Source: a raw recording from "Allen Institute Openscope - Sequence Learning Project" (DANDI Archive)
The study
Head-fixed mice passively watched three 2 s greyscale natural movie clips (A, B, C) while two-photon microscopy imaged four visual cortical areas at two depths each. Random-order sessions came before and after training on the fixed sequence A-B-C. The collection was made to ask whether cortical neurons come to predict a learned sequence, and whether this is common to several areas.

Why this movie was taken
It is one recording of many, not chosen for its content and possibly uneventful. Awake female mouse 687158 (132 days old, Cux2-CreERT2;Camk2a-tTA;Ai93), three earlier training sessions on record, 22 min into a random-order session. Posteromedial visual cortex (PM), 259 µm deep; GCaMP6f in upper-layer excitatory neurons brightens when a cell fires. Left: fluorescence, fixed contrast. Right: same field as dF/F against each pixel's median in this clip, black 0% to white +70%, so decreases are not shown; flickering speckle is noise. 142 frames over 59.32 s (about 0.42 s apart), each averaging 4 raw frames; motion-corrected, cropped, shrunk and smoothed. Pixels 1.21 µm. Onsets (s): A 2.8, 4.8, 6.8, 8.8, 20.8, 28.8, 44.8, 48.8; B -1.2, 0.8, 34.8, 40.8, 42.8, 52.8; C 10.8, 16.8, 18.8, 24.8, 36.8, 50.8; grey 12.8, 14.8, 22.8, 26.8, 30.8, 32.8, 38.8, 46.8, 54.8, 56.8, 58.8. Running speed 0 cm/s throughout.

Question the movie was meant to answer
Which cells in this field change fluorescence, when, and is there any relation to the clips or grey screen?

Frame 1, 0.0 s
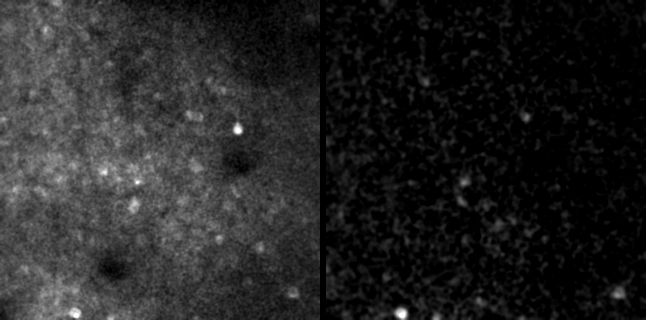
This field holds excitatory neurons of posteromedial cortex, a higher visual area, embedded in a haze of labelled dendrites and axons (neuropil). When a neuron fires, calcium enters through voltage-gated channels and binds GCaMP6f, which brightens within tens to hundreds of milliseconds and dims over roughly a second as calcium is cleared. Each 0.42 s frame therefore reports recent spiking, not single spikes. The unlabelled dark patches are probably blood vessels, and the dim far corner may lie under a surface vessel that absorbs light.

The random order of clips and grey lets us ask whether any cell follows a particular clip; one minute gives few repeats. The mouse is stationary, so running cannot explain changes here.

The network is now sparsely active, 1.2 s into clip B. One soma at the lower edge is well above its median, and a cell near the lower corner on the dim side is moderately raised, with fainter rises in a few central spots. These cells have probably fired recently, but one frame cannot tie that to B. By contrast, the brightest compact cell, beside the upper dark patch, shows no clear rise: its high resting fluorescence may reflect abundant indicator or steadily high calcium, rather than a new burst.

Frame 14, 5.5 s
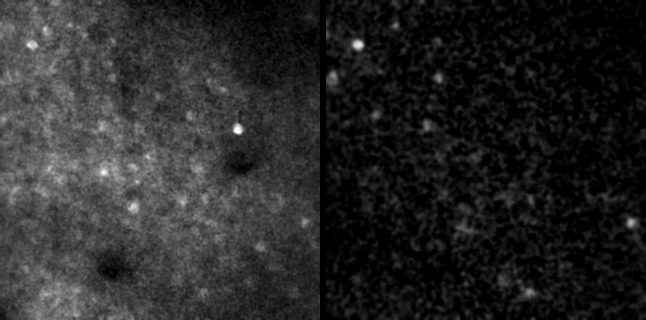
Activity passes from one small set of neurons to another, each firing briefly, rather than the whole field rising together. The lower-edge soma that was active at the start is near baseline by 0.8 s, while a neighbour on that edge and two cells near the lower left are raised. Late in the second B (2.5 s), another left-side cell lights up strongly with two weaker neighbours, which are still slightly raised at 3.8 s.

During the first A, a soma in the upper left exceeds most others at 3.8 s, is much dimmer by 4.6 s and faint by 5.5 s. This fits a short burst followed by calcium clearance. A cell near the far edge on the dim side peaks around 4.6 s and is fading. Now, 0.7 s into the second A, a ring-like soma near the upper corner has become active; its dim centre is probably the nucleus, which largely excludes GCaMP6f.

Different cells at different clip moments could reflect tuning to particular scenes or spontaneous firing; repeats must decide. The brightest compact cell stays steady, as before.

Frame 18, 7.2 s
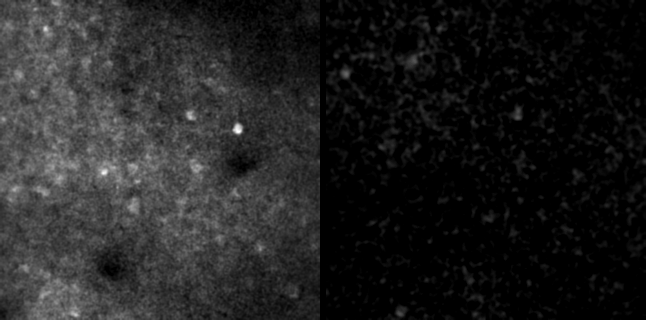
The active set shrinks over the second half of the second A clip, and the network is fairly quiet as the third A begins. The upper-corner soma stays strongly raised at 5.9 s, when another upper-field neuron joins it, but both are faint by 6.3 s. That rapid drop fits brief bursts followed by calcium clearance. Weaker, separate rises follow in a central neuron (6.3 to 6.7 s) and a cell on the lower edge (6.7 s, fading by 7.2 s), so the activity again changes hands.

The neuropil also dims by 7.2 s, to roughly 5% below its median in the lower half of the field but not in the upper left. A regional drop like this fits less shared dendritic and axonal activity better than a uniform change in the imaging.

At 0.4 s into the third A, only a left-side soma and a few other spots are modestly raised. The scenes that coincided with the 5.5 to 5.9 s activity also ran in the first A, and the upper-corner soma was weakly raised at the same moment then (3.4 to 3.8 s). Two matching rises in two As make it a first candidate for a clip response, and the third A has not yet reached that scene.

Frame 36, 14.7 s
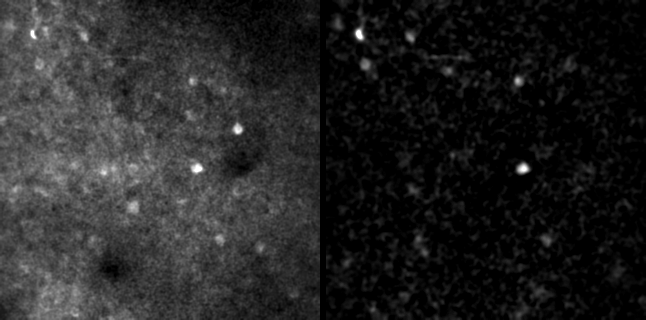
Two neurons now fire in repeated, strong bursts, and one of them fires at the same moment of two A clips. An upper-left soma is strong late in the third A (8.0 to 8.4 s) and again late in the fourth (10.1 to 10.5 s), 1.2 to 1.7 s into each. It is not strictly selective, because it fires again late in C (12.2 to 12.6 s) and stays strong in grey until about 14.2 s. The soma beside the upper dark patch bursts at 8.8 s, 10.9 s and from 12.6 s, then decays by 14.7 s. Each rise falls within about 0.2 s of a change of stimulus, too close at this frame rate to say whether the spiking came before or after it.

The upper-corner soma of 5.5 to 5.9 s fires hard at 7.6 s, 0.8 s into the third A, so it has now risen at the same scene in three As. It is quiet at 9.7 s in the fourth, so the response is not invariable.

The neuropil drops to roughly 7% below its median by 13.5 s, soon after C gives way to grey, which fits loss of visual drive. It is back above the median by 14.7 s, and other upper-field cells are raised, one strongly, so removing the clip does not silence the network.

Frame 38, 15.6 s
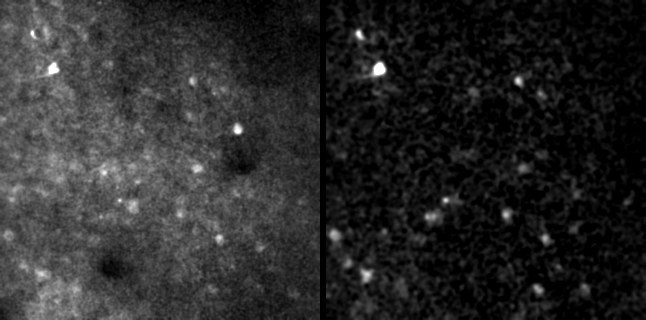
Firing moves to a new set of neurons while the screen stays grey, so these cells are being driven without a changing image. Grey began at 12.8 s, and the 14.8 s onset only continues it. By 15.6 s a response to the preceding clip's end is therefore less likely than spontaneous or internally driven spiking, though a slow off-response remains possible.

The strongest event is a soma in the upper left, not visibly raised at 15.1 s and above the display limit at 15.6 s. That jump within one frame interval suggests a burst of spikes. A thin process beside the soma brightens with it, probably a dendrite filled by calcium from back-propagating spikes. This is a different cell from its weaker neighbour, which was fading at 14.7 to 15.1 s.

Meanwhile the soma beside the upper dark patch dims steadily as calcium clears. Lower-field cells rise in turn: two by 15.1 s, already weaker at 15.6 s, then others in the centre and lower left. The neuropil climbs with them to roughly 7% above its median, the highest level so far, so activity in the field as a whole rebounds without an image.

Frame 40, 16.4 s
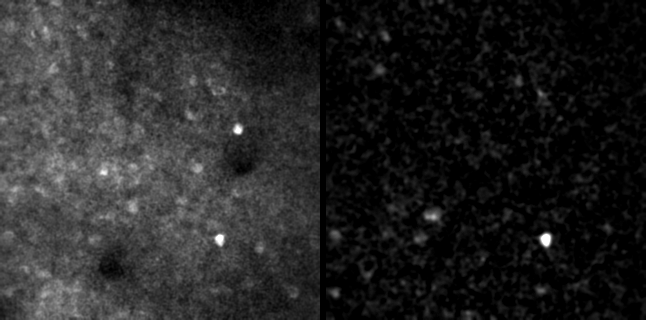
While the screen is still grey, most of the recently active cells fall quiet and one lower-field neuron fires harder. This soma, right of centre, is one of the two that rose at 15.1 s; it dips at 15.6 s, is strong at 16.0 s and is above the display limit at 16.4 s. GCaMP6f rises faster than this, so the second climb, over about 0.8 s, probably reflects renewed and continuing spiking rather than one brief burst.

The climb comes 3.6 s into grey and before C begins at 16.8 s, so C cannot have evoked it. Because clip order is random here, it is also weak evidence for anticipation of C.

The upper-left soma loses most of its signal by 16.0 s and is faint by 16.4 s, and its process is no longer visible, so its burst was short and calcium clears quickly. A left-edge cell peaks at 16.0 s and fades just as fast, while a left-of-centre cell stays modestly raised.

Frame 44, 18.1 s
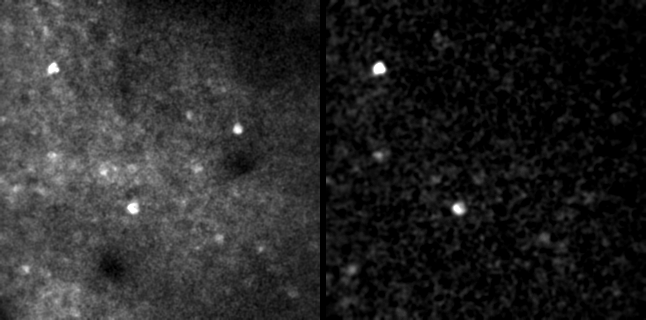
Two neurons begin firing strongly within a second of the grey screen giving way to C at 16.8 s, making them candidates for a clip response. A left-of-centre soma is modestly raised at 17.2 s, strong at 17.7 s and still strong at 18.1 s. An upper-left soma goes from near baseline to above the display limit by 17.7 s and stays there, which suggests continued spiking or a large calcium load. The second is the same soma that flared at 15.6 s in grey, so it does not need C to fire. A scene about 0.4 to 0.9 s into C, the return of contrast after grey, or spontaneous firing could each explain these bursts; C repeats at 18.8 s without grey before it, which offers a test.

Two left-side somata, one in the lower left, are also modestly raised by 18.1 s, 1.3 s into C.

The lower-field soma that fired before C remains high at 16.8 s, then decays to a trace by 18.1 s as calcium clears, so C did not sustain its burst. The moderately raised cell beside the new left-of-centre soma also fades; it is a separate cell.

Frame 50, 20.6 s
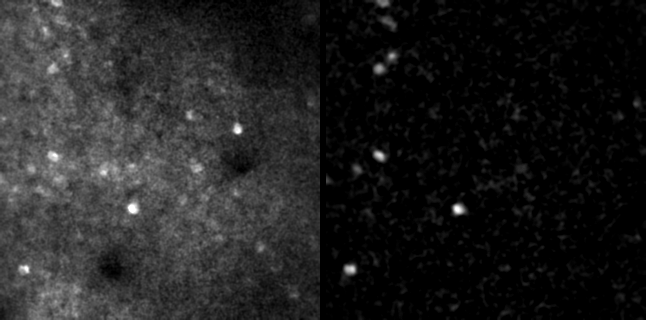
Three neurons fire at similar moments in both C clips, which suggests scene-related activity. The upper-left soma, strong at 18.1 s, falls to near baseline by 19.4 s, then exceeds the display limit at 19.8 s, 1.0 s into the repeat; its burst in the first of this pair appeared 0.9 s into C. The repeat follows C rather than grey, so a return of contrast is a weaker explanation, but the same soma also flared in grey at 15.6 s. A lower-left soma is weakly then moderately raised at 18.1 to 18.5 s, quiet from 18.9 s, and strong at 20.2 to 20.6 s. It was also raised late in the earlier C (12.2 to 12.6 s), so it has now fired late in three Cs. Another left-side soma, modest at 18.1 s, is strong by 20.6 s. These few repeats could still match by chance.

The left-of-centre soma dips at 18.5 s but is strong again by 18.9 s, earlier in the clip than before, then stays high before weakening at 20.6 s. This suggests continued spiking with less precise clip timing.

Other upper-left cells join at 19.8 s and fade by 20.6 s, perhaps sharing input.

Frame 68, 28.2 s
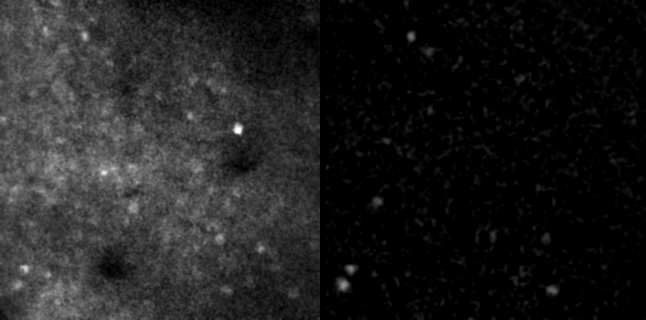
Two neurons fire late in C again, which strengthens the case for scene-related activity. The lower-left soma is already modestly raised as C begins, then climbs from 26.1 s to above the display limit at 26.9 s, just after grey returns. The left-side soma that was strong at 20.6 s is strong at 26.1 to 26.5 s. The lower-left cell has now been active late in all four Cs and its partner in the last three. The upper-left soma stays silent throughout this C, so its response is unreliable.

All the cells active at 20.6 s are quiet or nearly so by 21.9 s, in A. The upper-left soma that fired late in the third and fourth As is strong again at 22.3 s, 1.5 s into this A, but also fires in grey at 27.6 to 28.2 s.

During grey, a central soma bursts at 23.6 s, then a lower-corner soma from 24.0 s with fine, probably dendritic, processes brightening around it; it decays through C. A lower-edge neighbour rises at 24.0 s and again from 27.8 s, more than 1 s into each grey. The neuropil falls to roughly 6% below its median soon after each clip gives way to grey (23.6 and 27.3 s), as it did at 13.5 s.

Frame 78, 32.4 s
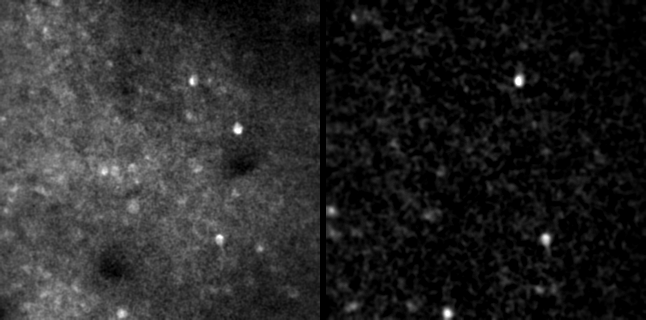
A small lower-field group fires across the change from grey to A, and a mostly different set fires during the next grey. At 29.0 s, 0.2 s into A, one soma exceeds the display limit with a faint neighbouring process, probably a dendrite. Its two raised neighbours were brighter at 28.6 s, before A, so the return of contrast did not start them; they fade by 29.4 s. The strongest soma stays high to 30.3 s. The upper-left soma, already active in grey, peaks again at 30.3 s, 1.5 s into A, the moment at which it fired in the third to fifth As.

By 31.1 s, 0.3 s into grey, almost every cell and the neuropil are near or below their medians, the neuropil by roughly 7%. This is the fourth clip-to-grey change in a row to be followed by such a fall, so loss of visual drive is the likeliest cause. The fine cell pattern stays sharp, which argues against a focus shift.

At 32.4 s, still in grey, the neuropil is back above its median. An upper-field, a lower-edge and a lower-field soma fire strongly, the last with a thin process; it also fired late in the two previous greys.

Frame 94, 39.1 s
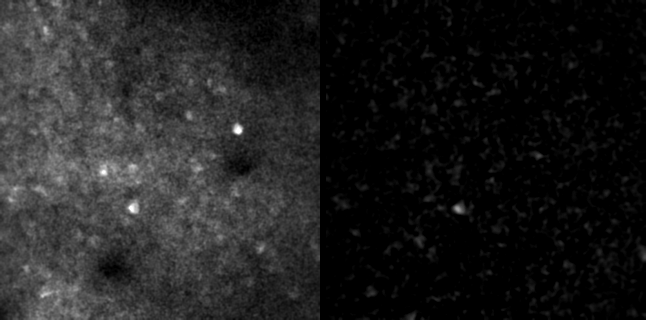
A left-side soma fires late in B, at the moment when it fired in the previous B. It is at baseline at 35.8 s, strong at 36.2 s (1.4 s into B) and still raised at 36.6 s, as at 2.1 to 2.5 s. It was silent through every A, C and grey in between apart from calcium decay, which suggests tuning to a late B scene. It had not clearly risen by 0.4 s, late in the B running when the movie began.

In grey, the lower-field and upper-field somata stay active until B begins. The upper one flares again at 34.1 s, so it needs no changing image. A left-of-centre soma is moderately raised at 35.8 s, in B, not clearly at 37.0 s, but strong at 37.9 s, 1.1 s into C, and still raised at 39.1 s. Activity in both clips argues against strict C selectivity. Another upper soma exceeds the display limit 0.2 s into C, but was already clearly raised at 36.2 s.

The upper-left and lower-left somata stay silent through this whole C, so the late-C response is not reliable.

At 39.1 s, 0.3 s into grey, the neuropil is falling again, as after each earlier clip-to-grey change, which fits lost visual drive. It was near its median at 33.7 s, in prolonged grey.

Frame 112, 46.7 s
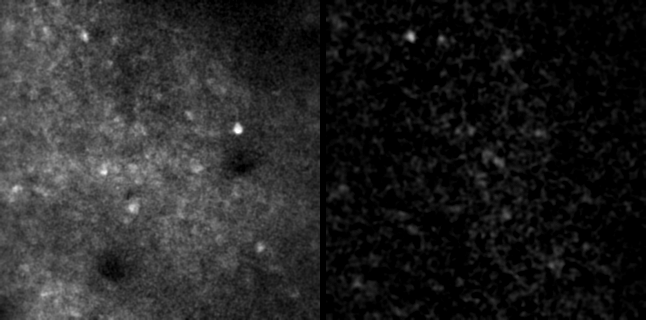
Two neurons repeat their clip timing: a left-side soma fires late in both Bs, and an upper-left soma fires late in A. The left-side soma is raised at 42.5 s and stronger at 42.9 s, quiet at 43.4 s, then raised again at 44.2 to 44.6 s. It has now fired 1.3 to 1.8 s into four Bs, which makes chance an unlikely explanation. The upper-left soma climbs from 45.9 s, peaks at 46.3 s, 1.5 s into A, and is still raised at 46.7 s. It has fired late in five of seven As, but it also fired in grey and once in C, so its selectivity is partial.

The left-of-centre soma is at baseline in grey (40.4 s) and rises late in the first B (42.5 s). It stays strong through the second, suggesting further spikes, and is weak by 45.4 s as calcium clears. Its bursts in B and C at different clip moments argue against tuning to a single scene.

A left-edge soma is also strong at 44.2 s and remains so 0.6 s into A, when other upper-left and lower-right cells join. All are near baseline by 46.7 s.

The neuropil recovers from its low at 39.5 s to its median by 41.7 s, in B, although the upper left lags.

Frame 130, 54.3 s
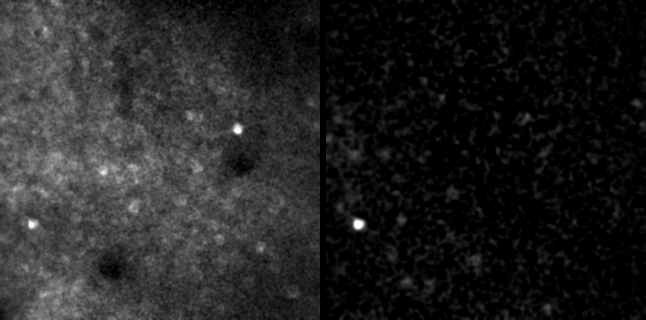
A left-side soma bursts strongly at 54.3 s, 1.5 s into B, the same cell and the same moment as in the previous four Bs. It is at baseline 0.4 s earlier and has no comparable burst in A, C or grey, so a response to a late B scene is now the best explanation. The upper-left soma rises again late in A (50.1 s), more weakly than before; it has now fired late in six of eight As.

Other firing is sparse. At 48.0 s, 1.2 s into grey, an upper-centre soma is above the display limit; by 49.2 s it is near baseline and a neighbouring cell is modestly raised instead. An upper-left corner soma is strong 0.4 s into A, but was already raised during grey, so A did not start its spiking.

C gives another negative test: the upper-left and lower-left somata stay silent throughout it. The lower-left cell has therefore fired late in the first four Cs but not the last two.

The neuropil is roughly 6 to 8% below its median from 47.1 to 48.4 s, after A gives way to grey, and recovers with the next A. A smaller dip spans the change from C to B near 53.0 s, so lost visual drive is not the only cause of such falls.

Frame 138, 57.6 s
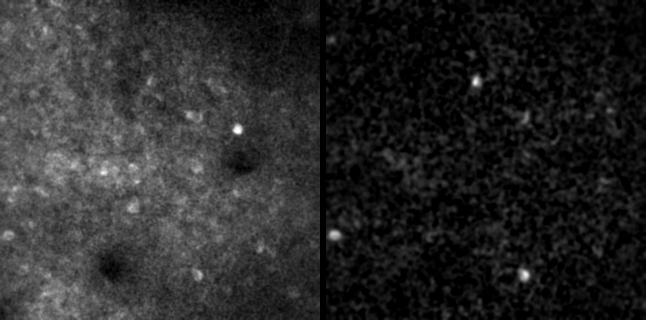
The network almost falls silent after B gives way to grey at 54.8 s, then recovers while the screen is still blank. The left-side soma dims by 54.7 s and is near baseline by 55.5 s, which fits a short burst followed by calcium clearance. A few central and lower-edge cells are modestly raised around the transition, but by 56.0 s almost every soma and the neuropil are near or below their medians. Only a lower-left corner cell is raised at 56.4 s.

Left-edge and upper-field somata then climb from 57.2 to 57.6 s, and a lower-field soma goes from baseline to strong within one frame interval, suggesting a burst. Because the 56.8 s onset only continues grey, no new image can have driven them. The left-edge soma also fired in the two earlier long greys (15.6 to 16.0 s and 32.8 s), so it may be active mainly when the screen stays blank.

The neuropil swings from roughly 7% below its median at 55.5 s to 8% above at 57.6 s. All seven clip-to-grey changes in the movie have now been followed by such a fall, so loss of visual drive probably explains it, even if it began slightly before 54.8 s. The rebound needs another source, perhaps spontaneous network activity.

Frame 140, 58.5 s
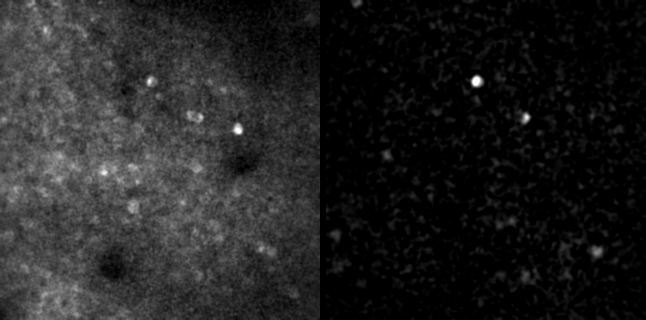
Firing narrows to two upper-field neurons while the screen stays grey, now 3.7 s after the last clip ended. The upper-field soma that was climbing at 57.6 s exceeds the display limit by 58.1 s and stays there at 58.5 s, so it probably kept spiking rather than firing one short burst. A second soma, one of a close pair nearby, goes from faint to strong over the same frames. Neither rise can be a response to a new image.

The left-edge and lower-field somata, both strong at 57.6 s, are weaker at 58.1 s and faint by 58.5 s, which fits calcium clearance after brief bursts. Weak rises in the left-centre are mostly gone within one frame interval, and a lower-right cell becomes modestly raised.

The neuropil settles from its 57.6 s peak to just below its median by 58.5 s, without the deep fall that follows the end of a clip. With grey throughout, visual drive cannot explain this swing; a passing spontaneous fluctuation is more likely.

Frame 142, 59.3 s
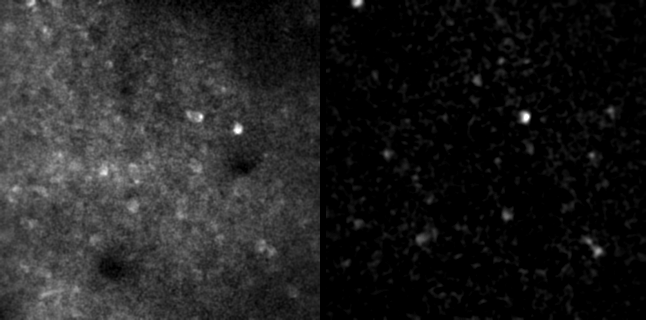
Activity changes hands once more in unbroken grey, since the 58.8 s onset brings no new image. The upper-field soma that led at 58.5 s is weaker by 58.9 s and faint by 59.3 s, so its spiking has probably stopped and calcium is being cleared. The active member of the nearby pair keeps climbing to the display limit over the same frames, which suggests continued spiking. A soma at the upper-left edge, faint at 58.5 s, is strong by 59.3 s; it is not the corner cell that fired near 49 s, which lies about 40 µm away. Weaker rises appear in a lower-field soma from 58.9 s and a lower-left cell at 59.3 s, while the lower-right cell stays raised and a neighbour joins it.

Across the minute, sparse firing in grey runs alongside real clip timing. The clearest case is the left-side soma that fired late in all five complete Bs. The upper-left soma fired late in six of eight As but also at other times, and the lower-left soma late in four of six Cs. Spontaneous or internally driven firing still explains much of the grey activity.

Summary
Excitatory neurons in upper-layer posteromedial cortex fire sparsely. Spikes admit calcium, GCaMP6f brightens, and the signal fades over about a second as calcium is cleared. Through the minute activity passed between small sets of cells, and the whole field never fired together. A left-side soma fired 1.3 to 1.8 s into every complete B (2.1, 36.2, 42.5, 44.2 and 54.3 s). An upper-left soma fired late in six of eight As (8.0, 10.1, 22.3, 30.3, 46.3 and 50.1 s), and a lower-left soma late in the first four of six Cs (12.2, 18.5, 20.6 and 26.5 s). Other cells fired in grey, such as an upper-left soma with its thin process at 15.6 s and a lower-field soma at 16.4 s. The neuropil fell after each of the seven changes from clip to grey, then recovered. It rose above its median in all three long greys, peaking near 15.6, 32.4 and 57.6 s. The movie ends with an upper-field pair member and an upper-edge soma firing strongly. Running was absent, so it cannot explain these changes.

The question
Some cells do follow the clips. The best case is the left-side soma: five of five complete Bs at the same moment, with no comparable burst in A, C or grey. It had not clearly risen by 1.6 s into the B already running at the start. The late-A soma is less selective, since it also fired in C at 12.2 s and in grey. The late-C soma failed in the last two Cs. An upper-corner soma rose 0.6 to 1.1 s into the first three As only. Among 243 candidate sites, some overlapping one cell, 26% followed the clips by a test that passes about 5% (14% at most) when the stimulus order is shuffled. Many other cells show no clear relation: a left-of-centre soma fired at different moments in B and C, and the upper-left soma of 15.6 s fired in grey as well as in two Cs. A left-edge soma fired in all three long greys, perhaps favouring a blank screen. Five to eight presentations per clip cannot exclude weaker tuning, and random order gives no test of learned prediction.

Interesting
The neuropil dropped to roughly 5 to 8% below its median within about a second of every clip-to-grey change. This fits loss of visual drive; in V1, neuropil responses to gratings are more reliable than those of neighbouring somata [PMC5519560]. My confidence is fairly high: the fine cell pattern stayed as sharp at the lows, the brightest cell did not dim, and three of four other recordings in this study show a fall too. The rebound in continuing grey (15.6, 32.4 and 57.6 s) cannot be visual; an off-response, spontaneous activity or arousal could drive it. Pupil size and longer greys would help separate these.

Thin processes brighten beside strongly active somata (15.6, 24.4, 29.0 and 32.4 s). They are probably dendrites filled with calcium by back-propagating spikes. I am fairly confident of the association but not the mechanism; crossing neurites could mimic it. Faster imaging of sparsely labelled cells, with somatic recording, would test it.

The brightest compact cell never rises clearly in the whole minute. It may hold abundant indicator or high resting calcium, or be an unhealthy cell. I am confident that it is steady but unsure why. Tracking it across sessions, checking whether indicator fills its nucleus, and measuring calcium by fluorescence lifetime would help.

